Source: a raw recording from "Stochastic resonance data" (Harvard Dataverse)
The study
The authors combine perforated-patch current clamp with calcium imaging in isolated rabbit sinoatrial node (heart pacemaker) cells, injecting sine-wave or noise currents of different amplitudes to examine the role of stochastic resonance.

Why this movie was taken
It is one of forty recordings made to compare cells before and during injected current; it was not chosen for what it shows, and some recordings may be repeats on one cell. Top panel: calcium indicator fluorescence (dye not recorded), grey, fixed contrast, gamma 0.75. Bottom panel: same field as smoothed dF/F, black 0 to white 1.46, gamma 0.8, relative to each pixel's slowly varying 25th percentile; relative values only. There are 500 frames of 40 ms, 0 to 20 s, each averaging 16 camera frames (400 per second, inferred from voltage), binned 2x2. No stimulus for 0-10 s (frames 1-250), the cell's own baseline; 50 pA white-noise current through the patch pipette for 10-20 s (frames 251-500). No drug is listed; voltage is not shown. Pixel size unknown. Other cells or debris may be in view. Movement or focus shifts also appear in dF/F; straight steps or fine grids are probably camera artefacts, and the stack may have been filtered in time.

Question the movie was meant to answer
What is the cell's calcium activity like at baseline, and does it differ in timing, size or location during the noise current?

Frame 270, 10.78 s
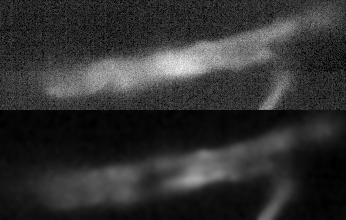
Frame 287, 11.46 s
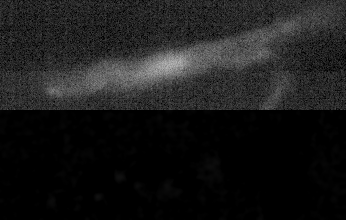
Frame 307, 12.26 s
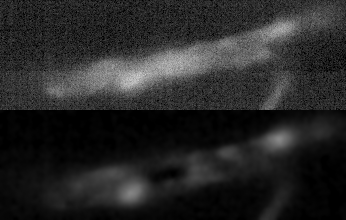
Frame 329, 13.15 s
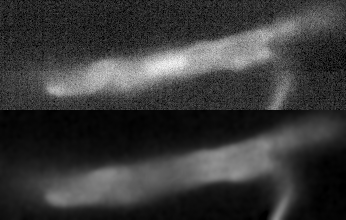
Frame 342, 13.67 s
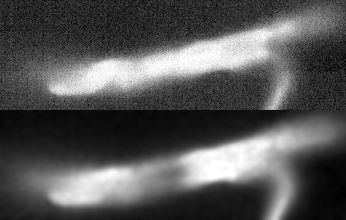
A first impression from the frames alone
A strong, cell-spanning calcium wave dies without a beat and precedes the longest pause. Seen: during noise, a release beside the oval (11.18 s) grows into a front spanning the cell width. It advances less than a cell width and is gone by 11.46 s. The rest of the cell rises faintly at 11.26 s and falls back. The next full beat comes about 0.85 s after the previous one; no baseline interval exceeds 0.70 s. Known: local release drives inward sodium-calcium exchange current and usually helps the membrane reach threshold. Inference: the exchange current came too early or too weak, or the injected current was hyperpolarising at that moment. The faint wide rise could be a subthreshold depolarisation. It shows a large release uncoupled from firing.

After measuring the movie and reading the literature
Large calcium wave fades without triggering a beat
In one rabbit heart pacemaker cell, 13 of 14 large local calcium releases were followed within about 0.16 s by a beat, but one, during injected noise current, died without a beat and fell in the longest gap between beats.

Before each beat, a pacemaker cell makes local calcium releases that are thought to drive inward exchange current and help the membrane to threshold (established knowledge). The voltage and injected current, which would decide why one such release failed, were not available, so the cause is untested.

What is seen is solid. In this one cell, 14 of 30 diastoles contain a large local release two or more frames before the next beat. In 13 the beat follows within 2-4 frames; at frame 281 it does not come for 11. That release starts beside the nuclear oval, becomes a front as wide as the cell, moves about 26-31 pixels, roughly one cell width, and is nearly gone by frame 287. A patchy rise of about a tenth of a beat appears elsewhere one frame later and falls back. The interval is 0.84 s, against 0.644 +/- 0.035 s at baseline. Saturation, motion and display scaling do not explain it. Averaging over 40 ms could blur the order of local and wide rises, but not create a moving front over several frames.

The link to noise is weak. One failure in 16 noise diastoles against none in 14 baseline ones is no difference. In recording 601, local events without a whole-cell transient are as common before noise (35) as during it (28). Recording 587 has 4 in noise and none before, but it had no full transients before noise; 616 has none. Timing in 587 and 601 is assumed.

The link to the pause is also weak. I first found that failed whole-cell bumps track interval length, but long intervals leave more room for a bump to fall; in a fixed early window the relation is absent (rho -0.22). A second weak bump at 12.87 s also lies in a long noise interval, but its spatial pattern differs. Coming too early is not enough either: a large release at the same latency, frame 429, was followed by a beat. A reset after the preceding early beat remains possible for this event, although only 1 of 4 early beats was followed by an unusually long interval.

The most economical reading is an ordinary local release that happened not to ignite a beat, perhaps because the membrane was held below threshold at that moment. Failed ignition after failed escalation of release is described with voltage in awakening guinea-pig cells (PMC8063038), and releases that disappear before the beat in rabbit cells (PMC3695077). The source paper reports larger subthreshold releases under noise in dormant cells. What remains is one clear example in a regularly firing cell.

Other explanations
1. Spontaneous failed release, unrelated to noise (about 30%). For: 35 local events before noise in 601; releases that end before the beat are known in rabbit cells; 1 of 16 versus 0 of 14 is no difference. Against: the largest baseline failed release in this cell has about one ninth of the mass.
2. Small or aborted action potential (about 20%; overlaps the preferred reading, so figures do not sum to 100). For: whole-cell rise of 0.12-0.14 of a beat; the source's Fig. 4 caption says noise-triggered action potential amplitude varies in dormant cells. Against: far below the smallest accepted beat, 0.75. Needs voltage.
3. Pause as reset after an early beat. For: the preceding interval was 0.56 s and the two sum to 1.40 s against 1.29 s for two baseline cycles. Against as a general rule: of 4 early noise-period beats (below baseline mean minus 2 SD), the next intervals were 0.84, 0.52, 0.68 and 0.60 s, so only 1 of 4 exceeds the baseline maximum. Not excluded for this event.
4. Hyperpolarising phase of the injected current. Plausible and untestable here.
5. Motion, focus, saturation or display artefact: rejected on the measurements above.
6. Optical spread making the wide rise: unlikely, as the signal dips between the wave and the far end.

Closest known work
Nearest overall: PMC8063038 (opened in passages). Guinea-pig dormant cells awakened by cAMP signalling; two missed ignitions of full action potentials preceded by failed escalation of local release (Fig. 4C), with voltage. Same: release that fails to ignite a beat. Different: species, drug-driven irregular awakening; no injected noise.
PMC3695077 (opened): rabbit cells, fast camera and perforated patch; some local releases terminate and disappear while others merge into the beat, some begin early in diastole, and long cycles have less synchronised releases. Different: no noise current, and no single wave this large in a long cycle in the passages read.
PMC13174630 (source, opened): enlarged subthreshold releases under noise, in dormant cells.
Left as new: only one example of a wave-sized failed release in a regularly firing rabbit cell during noise current.
Not opened beyond search text: PMC5612473, PMC9730041, PMC4337365, PMC3403383.

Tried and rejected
Bump versus interval length: rho 0.86 did not survive as evidence once length bias was considered (fixed early window -0.22; equal-length windows 0.51 on near-zero values). Failed local release versus interval: rho 0.22, p 0.42; fixed-window local mass -0.15, p 0.59. Shared pattern of bumps 283 and 322: -0.53. Earliness as sole reason for failure: contradicted by frame 429. A compensatory pause after early beats in general: 1 of 4. Phase correlation on unsmoothed frames gave exact zeros, probably locked to camera pattern, and was discarded; a second version failed on a library argument. Automatic regions for 578 and 588 were unsuitable.

